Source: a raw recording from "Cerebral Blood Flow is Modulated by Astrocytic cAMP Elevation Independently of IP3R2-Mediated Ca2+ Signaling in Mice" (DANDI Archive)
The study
The authors ask whether a rise in astrocyte cAMP changes blood vessel diameter in mouse cortex, and whether this needs calcium release through the IP3 receptor type 2 (IP3R2). AAV delivers bPAC, a bacterial enzyme that makes cAMP under blue light, to cortical astrocytes.

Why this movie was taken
It is one of many recordings comparing IP3R2 knockout and wild-type mice given the same light pulse; it was not chosen for what it shows and may be uneventful. The mouse is an awake 14-week female knockout. Somatosensory cortex is seen from above with a one-photon macroscope; single cells are not resolved. Left: fluorescence of Pink Flamindo in astrocytes (brighter when cAMP rises); vessels are dark. Right: smoothed brightness change from the first 18 s, -12% (black) to +12% (white), mid-grey none. Blue light is on from 18.9 to 19.9 s; the even flash then is light leaking into the camera. The clip runs 0 to 119.2 s, 150 frames 0.8 s apart, each averaging 4 raw frames; it is an excerpt (raw frames 231-830 of 1600). Motion and bleaching are not corrected; these and blood volume also alter brightness. Scale not recorded; orientation may be rotated or mirrored.

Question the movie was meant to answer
Does the astrocyte cAMP signal change after a blue-light pulse in a mouse lacking IP3R2, and if so when, where and for how long?

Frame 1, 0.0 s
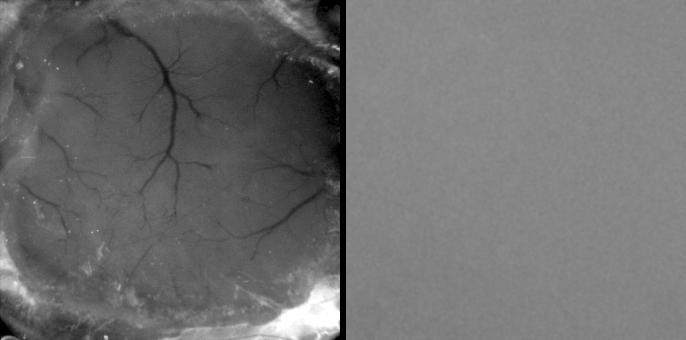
Astrocytes across the somatosensory cortex of this awake mouse carry Pink Flamindo, which brightens when cAMP binds, so the diffuse glow between the vessels is the pooled signal of many cells and their fine processes. Branching pial vessels stand out as dark trees because blood lacks the sensor and haemoglobin absorbs light. Beneath them, astrocyte endfeet wrap penetrating vessels, placing astrocyte signalling next to the muscle and pericytes that set vessel diameter.

Normally, noradrenaline and other transmitters raise astrocyte cAMP through Gs-coupled receptors and adenylyl cyclase, and phosphodiesterases break it down. Here, blue light will bypass the receptors: bPAC makes cAMP directly from ATP and, in other work, stays active for seconds after light ends. This knockout lacks IP3R2, the main route for astrocyte calcium release from the endoplasmic reticulum. bPAC itself does not need that channel, so cAMP could rise anyway; whether it does is the test.

The tissue is now at rest before the pulse. The change map is almost uniformly mid-grey, without local hot spots or vessel-shaped changes, so no regional cAMP or blood-volume event is evident. This shows only that brightness is near its own baseline; the resting cAMP concentration cannot be read from it.

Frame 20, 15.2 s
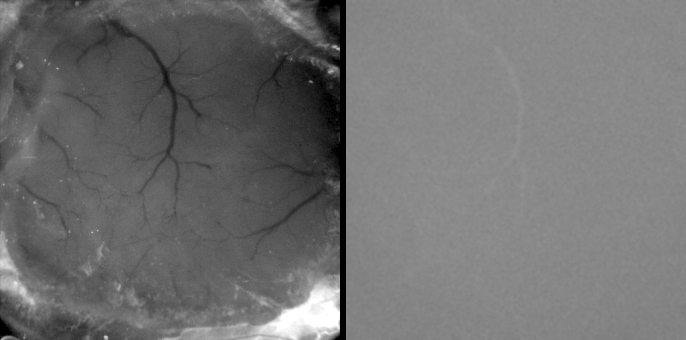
The cortex is still unstimulated, so bPAC cannot explain what happens here. Through 13.6 s the tissue stays within about one percent of baseline without any lasting trend. At 14.4 s the large central pial vessel and its branches turn faintly bright in the change map, joined by weaker lines along the large edge vessel and small side trees. By 15.2 s the central trunk still shows the change while the other trees have mostly faded.

A vessel carries no sensor, so these lines probably report less light absorbed by blood. The central trunk's shadow becomes roughly 7% shallower while the vessel barely broadens and stays in place, which argues against a sideways shift or defocus. In other awake mice, cortical vessels show spontaneous vasomotion at 0.05 to 0.25 Hz (PMC12361817), and a small constriction or emptying of that kind would fit, although no narrowing can be resolved here.

The tissue brightens by only about one percent, evenly and together with the vessels, as expected if less haemoglobin absorbs its light, so there is no evidence of a cAMP rise. Later vessel-shaped changes must be judged against this pre-light variability.

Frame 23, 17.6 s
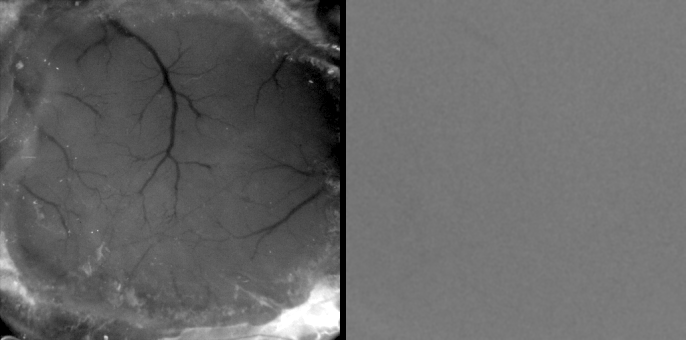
The cortex is still in its resting state about a second before the light, and the brightening along the central vessel proves short-lived. It is gone by 16.0 s, when a smaller vessel near the window's edge darkens briefly instead, and traces of the central tree are then slightly dark at 16.8 and 17.6 s. The bright phase lasted only two views, and its reversal comes without a measurable shift of the brain, so a small pulsation in vessel blood content fits better than movement.

The tissue meanwhile dims by nearly two percent in total, from just above to just below baseline, as the central vessel darkens. More haemoglobin absorbing light in vessels and tissue together would explain both, better than a synchronous drop in astrocyte cAMP. Post-light changes must therefore outlast or exceed these whole-field swings to count as a cAMP response.

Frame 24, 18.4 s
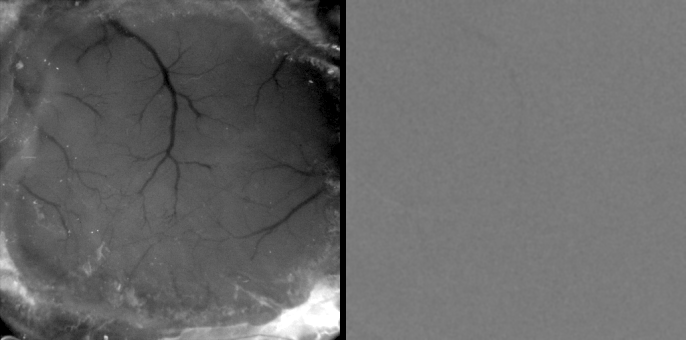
The cortex is still at rest in this last view before the blue light. The even flash has not appeared, so bPAC should still be almost inactive and astrocyte cAMP set by the cells' own cyclases and phosphodiesterases. The tissue recovers a fraction of a percent toward baseline, evenly across the window. Such a small, uniform reversal fits the earlier swings in blood volume better than a cAMP change, which should persist in the astrocytes.

The central pial vessel stays faintly dark for a third view, while a small vessel near the window's edge is faintly bright. The brain does not measurably shift, so small, independent changes in blood content are the simplest reading of these opposite signs. The central vessel's persistence keeps slight dilation possible, but the change is too weak to establish it. The response to light therefore starts from a nearly flat but not perfectly still baseline.

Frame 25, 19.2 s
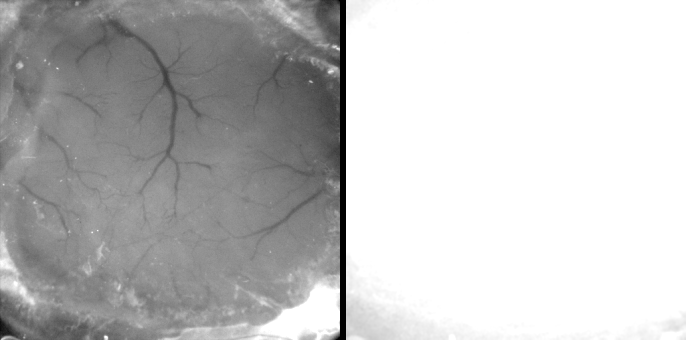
The astrocytes are now receiving the blue pulse, which should switch on bPAC: its flavin-binding domain absorbs the light and releases the attached cyclase to turn ATP into cAMP. This step needs neither a receptor nor IP3R2, so the knockout should not block it directly.

The frame cannot show whether cAMP is already rising. The whole field brightens within one frame, including the sensor-free vessels, and the change map saturates almost everywhere. Only the already bright rim falls short of saturation, as expected when a similar amount of stray light is added to a higher baseline. This is light leaking into the camera, and it would hide an early rise of a few percent in Pink Flamindo.

The pial vessels keep their course and show no obvious change in width, although the leak lowers their contrast. Any cAMP signal must be judged after the light ends, as brightness that remains or grows in the astrocyte-filled tissue.

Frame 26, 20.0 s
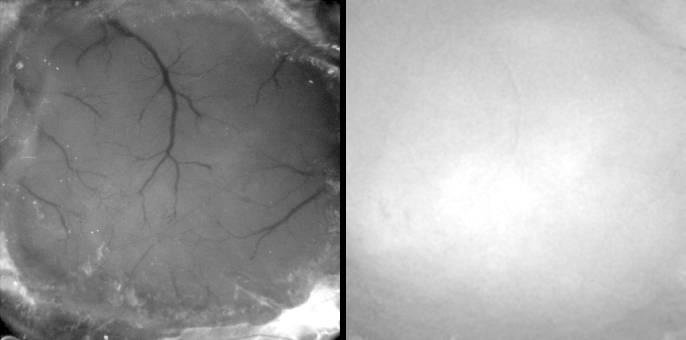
Astrocytes may now be accumulating cAMP, because bPAC made active during the pulse should keep cyclising ATP for seconds after the light ends. The frame cannot prove it yet: most of the flash has gone, but this averaged image probably still includes the last of the pulse, and even the rim outside the healthy cortex remains several percent above baseline.

The remaining brightness is strongest in a broad patch of cortex just beyond the forks of the central pial vessel, about 12% above baseline, and fades toward the window's edges. Purely even stray light should instead raise the dimmest cortex and the dark vessels most in percentage terms, so a Pink Flamindo signal probably contributes. The patch may mark where blue light or bPAC expression is greatest, although an unevenly spread leak could look the same.

The central vessel shows a faint dark trace, deeper than any of its pre-light dips but without measurable widening. Blood carries no sensor, so a vessel lagging behind astrocytes that have begun to brighten would look like this, and dilation is not needed. A cAMP signal should persist in the coming seconds; leak cannot.

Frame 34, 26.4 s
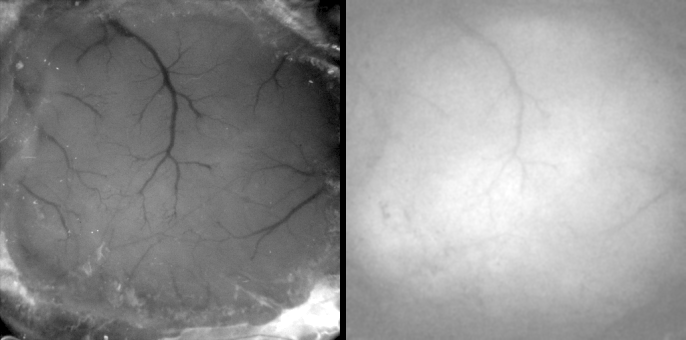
The knockout astrocytes now probably hold raised cAMP: about 6 s after the light ended, most of the cortex is still roughly 5 to 11% above baseline, while the rim has fallen to within a few percent. Leak would have vanished by 20.8 s, so persistence confined largely to the cortex supports the Pink Flamindo reading. Beyond the central vessel's forks the signal already stood near 11% at 20.8 s, touched about 12% near 24 to 25 s and is back near 11%, so most of the rise came during or just after the pulse. Lingering bPAC synthesis probably now about balances phosphodiesterase breakdown, without needing IP3R2. The main alternative is photoactivation of the sensor's mApple-type fluorophore; blue light alone changed Pink Flamindo little in cultured cells (PMC5544736), but this cortex still needs a control without bPAC.

The response stays strongest just beyond the forks, favouring a patch of greater light or bPAC expression over uneven leak.

The central vessel is briefly bright at 20.8 s, like its pre-light flicker, then turns darker than its surroundings, and by 26.4 s its branches and the large edge vessel join it. Its width changes by no more than a few percent. Blood without sensor, lagging behind brightened tissue, explains most of this trace; a small increase in blood may add to it.

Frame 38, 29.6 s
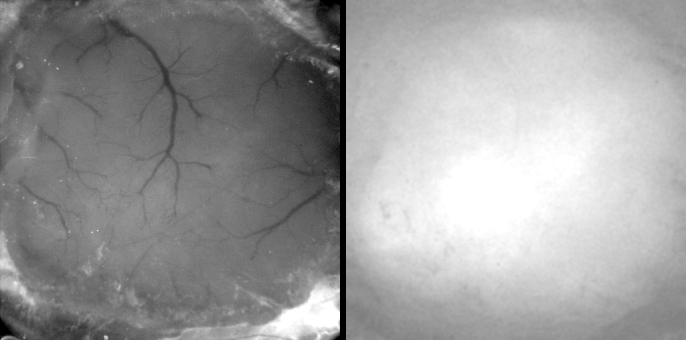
The knockout astrocytes probably hold a steady high cAMP about 10 s after the light ended, rather than a climbing one. The signal is unchanged from 26.4 to 27.2 s, then the whole window brightens by about 1.5 percentage points by 29.6 s, and cortex beyond the central vessel's forks passes the map's 12% ceiling. Weakly responding outer cortex gains as many points as the patch, and the upper rim does too, so the patch's advantage over outer cortex stays near 6 points. Extra cAMP made by bPAC should instead add most where the response is strongest. The enlarging saturated area is therefore this shared rise crossing the display's limit, not a signal spreading between cells.

The dark traces of the central and edge vessels fade from 27.2 s and are faint by 29.6 s, while the central trunk neither shifts nor widens beyond noise. Less haemoglobin absorbing light, as in a brief fall in blood volume, would lighten vessels and tissue together and best explains the peak. A trace caused by sensor-free blood beside bright tissue should not fade by itself, so this vascular swing is superimposed on it. bPAC may still be active, but only as fast as phosphodiesterases remove its product.

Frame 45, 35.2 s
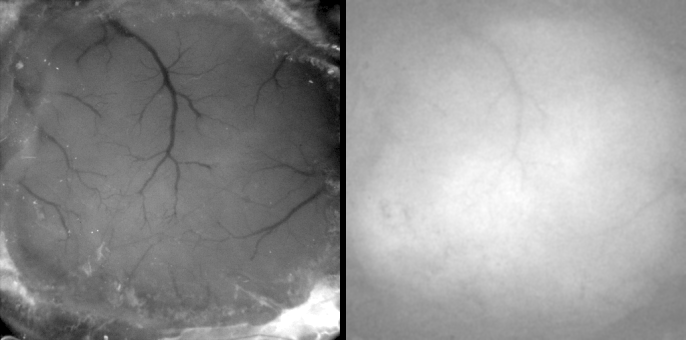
The knockout astrocytes probably still hold high cAMP 15 s after the light. Cortex beyond the central vessel's forks drops below the map's 12% ceiling by about 31 s, holds near 11.6% and reaches about 11% at 35.2 s. This is the same level as a few seconds after the pulse, so the 28 to 30 s maximum was a brief swing on a plateau rather than the turning point of cAMP production. Lingering bPAC activity and phosphodiesterases still appear nearly balanced; the outer cortex loses about as many points as the patch over this interval, so no local loss of cAMP is yet evident.

As the tissue dims from 29.6 to 31.2 s, the central pial vessel and its branches darken again and stay dark, and the large edge vessel joins faintly by 35.2 s. The first part fits blood returning after the shared brightening, with more haemoglobin absorbing light. The lasting part has the depth seen at about 24 to 26 s, when the tissue was equally bright, and the trunk is at most about two percent wider than before the light. Sensor-free blood beside brightened astrocytes explains it without lasting dilation.

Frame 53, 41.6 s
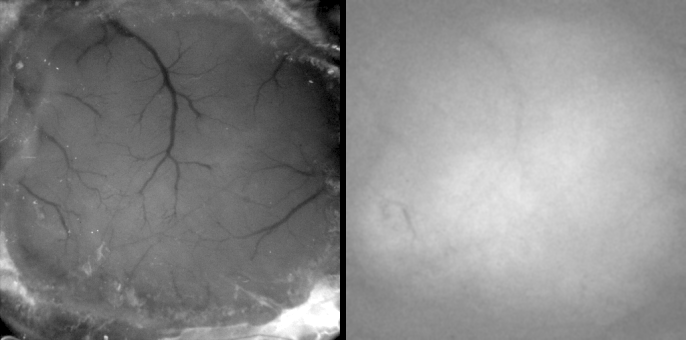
The knockout astrocytes probably still hold raised cAMP about 22 s after the light, but the plateau is ending: cortex beyond the central vessel's forks falls from roughly 11% to 9% above baseline. This could be phosphodiesterases overtaking a bPAC that is switching off in the dark. However, the outer cortex loses about two points as well and the rim about one, so the patch keeps its full advantage of about six points over outer cortex. A shared change, such as blood volume or bleaching, probably contributes alongside any breakdown. The responding patch stays in place and clearly exceeds the rim, so the local cAMP response has not ended.

The central vessel's dark trace weakens at 36.0 s, returns by 37.6 s and is faint again by 40.8 s, on top of a slow fading that follows the tissue signal. With no measurable brain shift, small pulsations in blood content fit these reversals better than movement or sustained dilation. A small vessel near the window's edge darkens at 40.8 s and more sharply at 41.6 s, while the central one stays faint. A brief local increase in its blood is possible; similar edge-vessel flicker occurred before the light.

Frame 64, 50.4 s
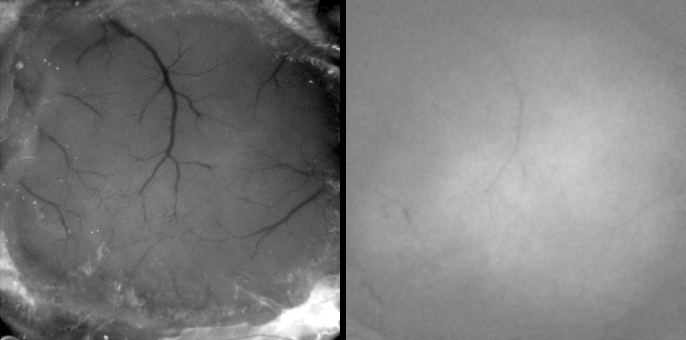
The knockout astrocytes probably still hold raised cAMP about 30 s after the light, but the response is subsiding unevenly. Cortex beyond the central vessel's forks falls from about 9% to 6% above baseline, whereas cortex between the forks and the large edge vessel, which had always been weaker, falls only from about 8% to 6% and now matches it. Shared blood volume or bleaching cannot make one area overtake another, so cAMP is probably clearing faster beyond the forks. Phosphodiesterase activity or the remaining bPAC activity may differ between these areas. The outer cortex, where the response was weakest, is within about two percent of baseline, and the rim has almost returned to it.

The central vessel's dark trace appears at 44.8 s, is nearly gone by 46.4 s and returns most clearly at 50.4 s, with its branches. The edge vessel darkens at the same moments, and the tissue dims with them. Without a measurable shift, shared small pulsations in blood content fit this best. A short segment of the small edge vessel stays dark throughout, so slight lasting dilation there remains possible.

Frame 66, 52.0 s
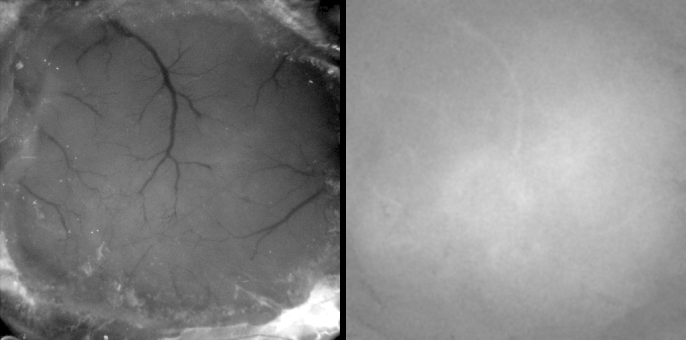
The knockout astrocytes probably still hold raised cAMP about 32 s after the light, because the two areas beside the central vessel's forks stay about five points brighter than the outer cortex. After dimming slightly at 51.2 s, the whole window brightens by roughly one and a half percentage points at 52.0 s. A rise this quick and widely shared, about as large as the biggest pre-light steps, is unlikely to be renewed cAMP synthesis and does not overturn the slow decline.

The central vessel's dark trace fades by 51.2 s and becomes faintly bright by 52.0 s, as does a small branch near the window's edge. Less blood would explain both signs, since less haemoglobin would absorb light in vessels and tissue, perhaps during a brief constriction. The trunk neither shifts nor blurs as its shadow lightens, so movement or refocusing is less likely.

The edge-vessel segment that had stayed dark has largely lost its trace, so lasting dilation there is not supported.

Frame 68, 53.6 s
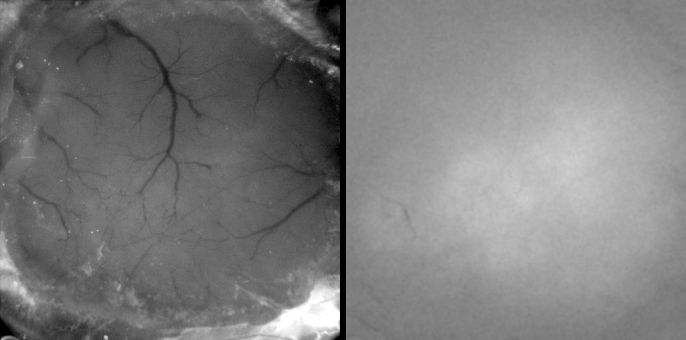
The knockout astrocytes probably still hold raised cAMP about 34 s after the light, because cortex beside the central vessel's forks remains clearly brighter than the outer cortex. The area between the forks and the large edge vessel, near 6%, is now at least as bright as the one beyond the forks, so the remaining cAMP is shifting toward the slower-clearing area. The whole window, however, dims by one to two percentage points over 1.6 s, undoing the brief rise at 52.0 s. So quick a reversal, shared by responding and outer cortex, fits blood volume better than a sudden burst of phosphodiesterase activity, and supports my reading that the preceding rise was not new cAMP synthesis.

The central vessel's bright trace has almost gone by 52.8 s and is faintly dark at 53.6 s. A refilling vessel would absorb more light and help dim the tissue. The small edge vessel darkens sharply at 53.6 s, more than the central one, so local blood content may vary on top of a shared pulsation; its on-off course argues against lasting dilation.

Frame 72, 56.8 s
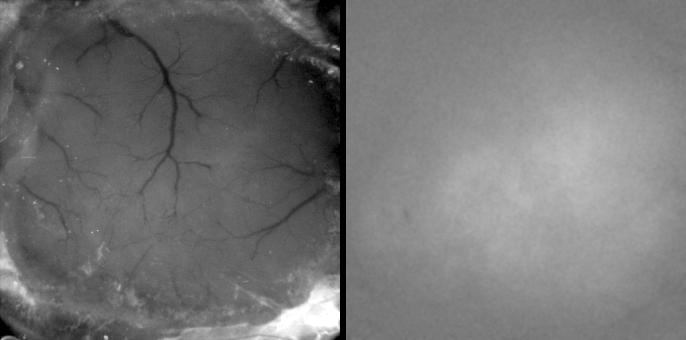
The knockout astrocytes probably still hold raised cAMP about 37 s after the light, though less than before. Cortex beyond the central vessel's forks falls from about 6% to 4%, while the area between the forks and the large edge vessel still holds nearly 5% and is now clearly the brightest. The outer cortex dims by about one point too and lies close to baseline, so part of the loss is shared and may be blood volume or bleaching. The changing contrast between areas is the better evidence that phosphodiesterases are clearing cAMP at different rates, or that bPAC shuts off at different times.

The central vessel and its forks darken at 54.4 s and largely lose their trace by 55.2 s, too briefly for the sustained dilation that might follow a lasting cAMP rise. The small edge vessel shows a faint bright line with a dark spot at 55.2 s, then only a small dark spot. The cortex around both vessels does not measurably shift, so brief, partly independent changes in blood content are the likelier cause.

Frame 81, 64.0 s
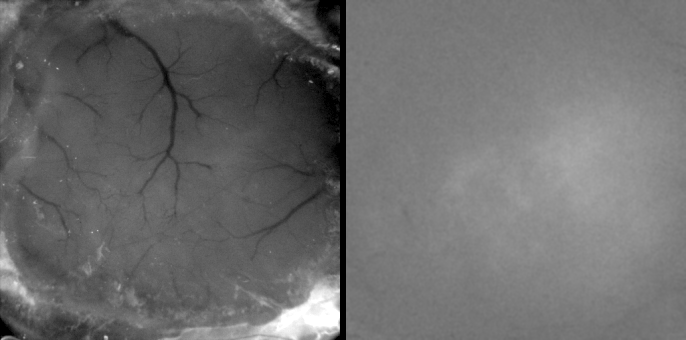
The knockout astrocytes probably still hold some extra cAMP about 44 s after the light, but the response is fading and becoming patchier. Cortex beyond the central vessel's forks loses nearly three percentage points and is left only about 1% above baseline. Cortex between the forks and the large edge vessel loses about two, keeps roughly 3% and carries the strongest remaining signal. This area started with the weaker response, so a larger initial cAMP load cannot explain why it lasts longest. Slower phosphodiesterase breakdown or longer bPAC activity there would fit, neither of which this signal can separate.

The outer cortex dims too and now lies at or slightly below baseline, so bleaching or blood volume still contributes to the loss, and the absolute brightness may understate the remaining cAMP.

The central vessel's dark trace becomes steadily fainter as the tissue signal falls, as expected for sensor-free blood beside astrocytes returning to baseline, and small edge vessels flicker separately, so no lasting dilation accompanies the decline.

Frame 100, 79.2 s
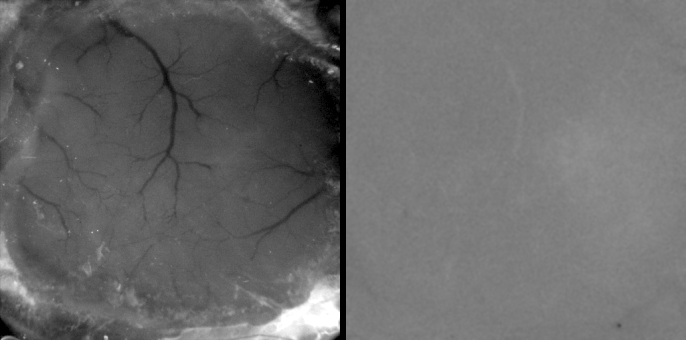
The knockout astrocytes have probably cleared most of the extra cAMP by 59 s after the light. The strongest remaining area, between the central vessel's forks and the large edge vessel, falls from roughly 3% to 1% above baseline, while the weaker area beyond the forks has merged with its surroundings. The remaining area also loses contrast against outer cortex, from almost four points to about one, which shared bleaching or blood volume cannot easily explain. This fits phosphodiesterases degrading cAMP after bPAC has largely switched off in the dark.

The fade is not perfectly smooth: the whole window brightens slightly at 67.2 to 68.8 s, then dims by 71.2 s, within its earlier shared swings. The last signal lies away from the original maximum, in an area that was already responding, so it marks slower local decay rather than cAMP travelling between cells.

Small edge vessels turn bright at 72.0 s and one dark at 76.8 s, and the central vessel is faintly bright at 79.2 s, as it was before the light. Brief changes in blood content remain likelier than a lasting diameter change.

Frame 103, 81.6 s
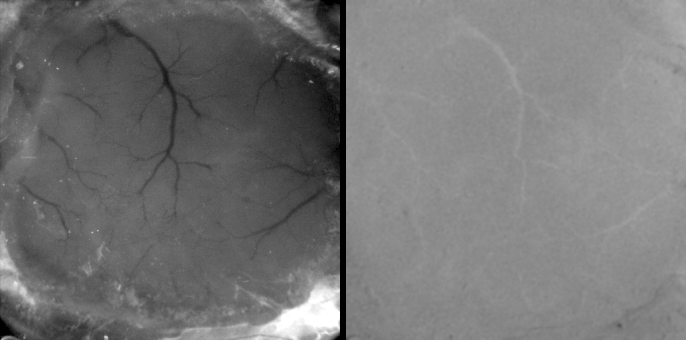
The cortex now probably holds slightly less blood; a new rise in astrocyte cAMP is less likely. Over 2.4 s, bright traces build stepwise along the central vessel and its forks, then along the large edge vessel and most smaller trees, while the whole window brightens by one to two percentage points. Less haemoglobin would brighten both vessels and tissue, as in a shared constriction. The central trunk's shadow becomes shallower without broadening, which argues against defocus. A shift of a small fraction of that vessel's width, and dark streaks at the window's rim, show that some movement accompanies the change, perhaps because the mouse stirred.

The area between the forks and the large edge vessel does not lead this rise and now barely stands out, so resumed bPAC activity is unlikely. In other mice, noradrenergic fibres had to be stimulated for more than 10 s before astrocyte cAMP rose measurably (PMC6981284), so a brief arousal is unlikely to supply it through receptors.

The faint central trace at 79.2 s, which I grouped with brief flicker, now looks like the start of this broader change.

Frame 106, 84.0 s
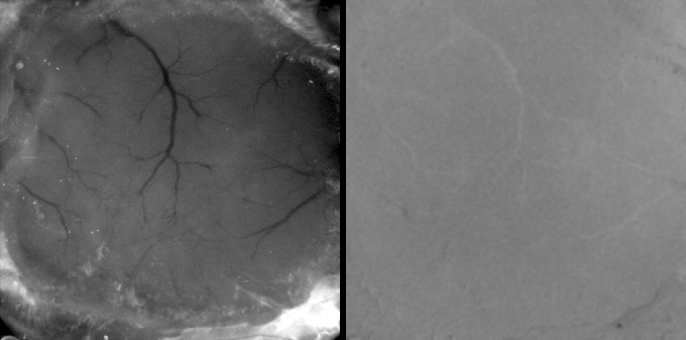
The cortex loses the shared brightening of the previous view within about 2 s, returning close to baseline. The patch between the central vessel's forks and the large edge vessel stays faintly brighter than its surroundings. So quick and widespread a reversal fits blood volume or brain position better than cAMP breakdown, and supports the view that the rise was not resumed bPAC activity. The patch's remaining contrast leaves room for a little uncleared cAMP in its astrocytes, at the limit of what can be seen.

The central vessel and its forks fade but stay faintly bright, now for about 5 s. This outlasts most earlier flicker, so slight constriction remains possible, although a lingering focus change would look similar. Two small vessels on the opposite side of the forks from the patch do not follow: one darkens by 82.4 s and part of the other at 83.2 s, and both traces largely vanish by 84.0 s. These opposite, brief changes point to some movement or tilt, and weaken the single window-wide constriction I considered at 81.6 s.

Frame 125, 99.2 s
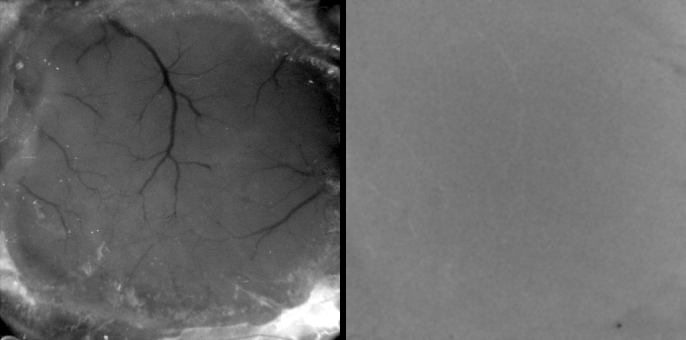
The knockout astrocytes have probably returned close to their pre-light cAMP by 79 s after the pulse. The area between the central vessel's forks and the large edge vessel is still barely brighter than outer cortex at 88.8 s, but no longer stands out by 94.4 s. This completes the slow fade and fits phosphodiesterases clearing what bPAC made.

By 99.2 s, the middle of the cortex lies slightly below its own baseline and the surrounding tissue, roughly reversing the earlier contrast. An undershoot in cAMP is possible, but bleaching where excitation is strongest, or slightly more blood there, would look the same. Uncorrected bleaching could also hide a small cAMP remainder.

The central vessel does not stay bright but pulses: it is clear at 87.2 to 88.0 s, gone by 89.6 s, visible again at 91.2 s, bright with most other trees at 95.2 s and nearly absent at 96.0 s. The whole window brightens by about one percent at 88.0 and 95.2 s, so recurring small falls in blood content fit best. At 86.4 s the vessel seems paired with a thin dark edge, which reflects slight displacement and makes that single view unreliable.

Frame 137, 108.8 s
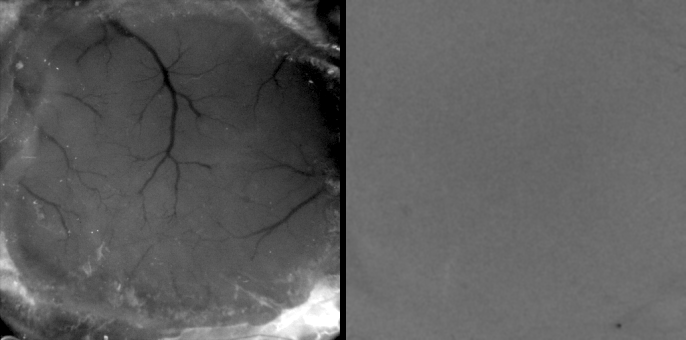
The knockout astrocytes show no renewed cAMP response 81 to 89 s after the pulse, and what varies now looks mainly vascular. The central vessel and its forks turn bright at 100.0 to 100.8 s, lose that trace by 102.4 s, brighten again at 104.8 to 105.6 s and lose it by 107.2 s. The large edge vessel brightens at the same two moments, as does the whole window. Small repeated falls in blood content would lower haemoglobin absorption in vessels and tissue together; the central trunk does not broaden as it should if focus were lost. With the similar episodes at 88.0 and 95.2 s, the events recur about every 5 to 7 s, within the 0.05 to 0.25 Hz range of vasomotion in other awake mice (PMC12361817), although so few cycles cannot establish a rhythm or show that the muscle constricts.

The dimmer middle of the cortex is fainter at 100.8 s, returns by 104.0 s and is barely visible at 108.8 s. Bleaching would not reverse, so blood volume now explains it better than the bleaching or cAMP undershoot I offered at 99.2 s.

By 108.8 s the cortex lies roughly two percent below baseline almost evenly, which fits shared blood volume or gradual bleaching and could hide a small cAMP remainder.

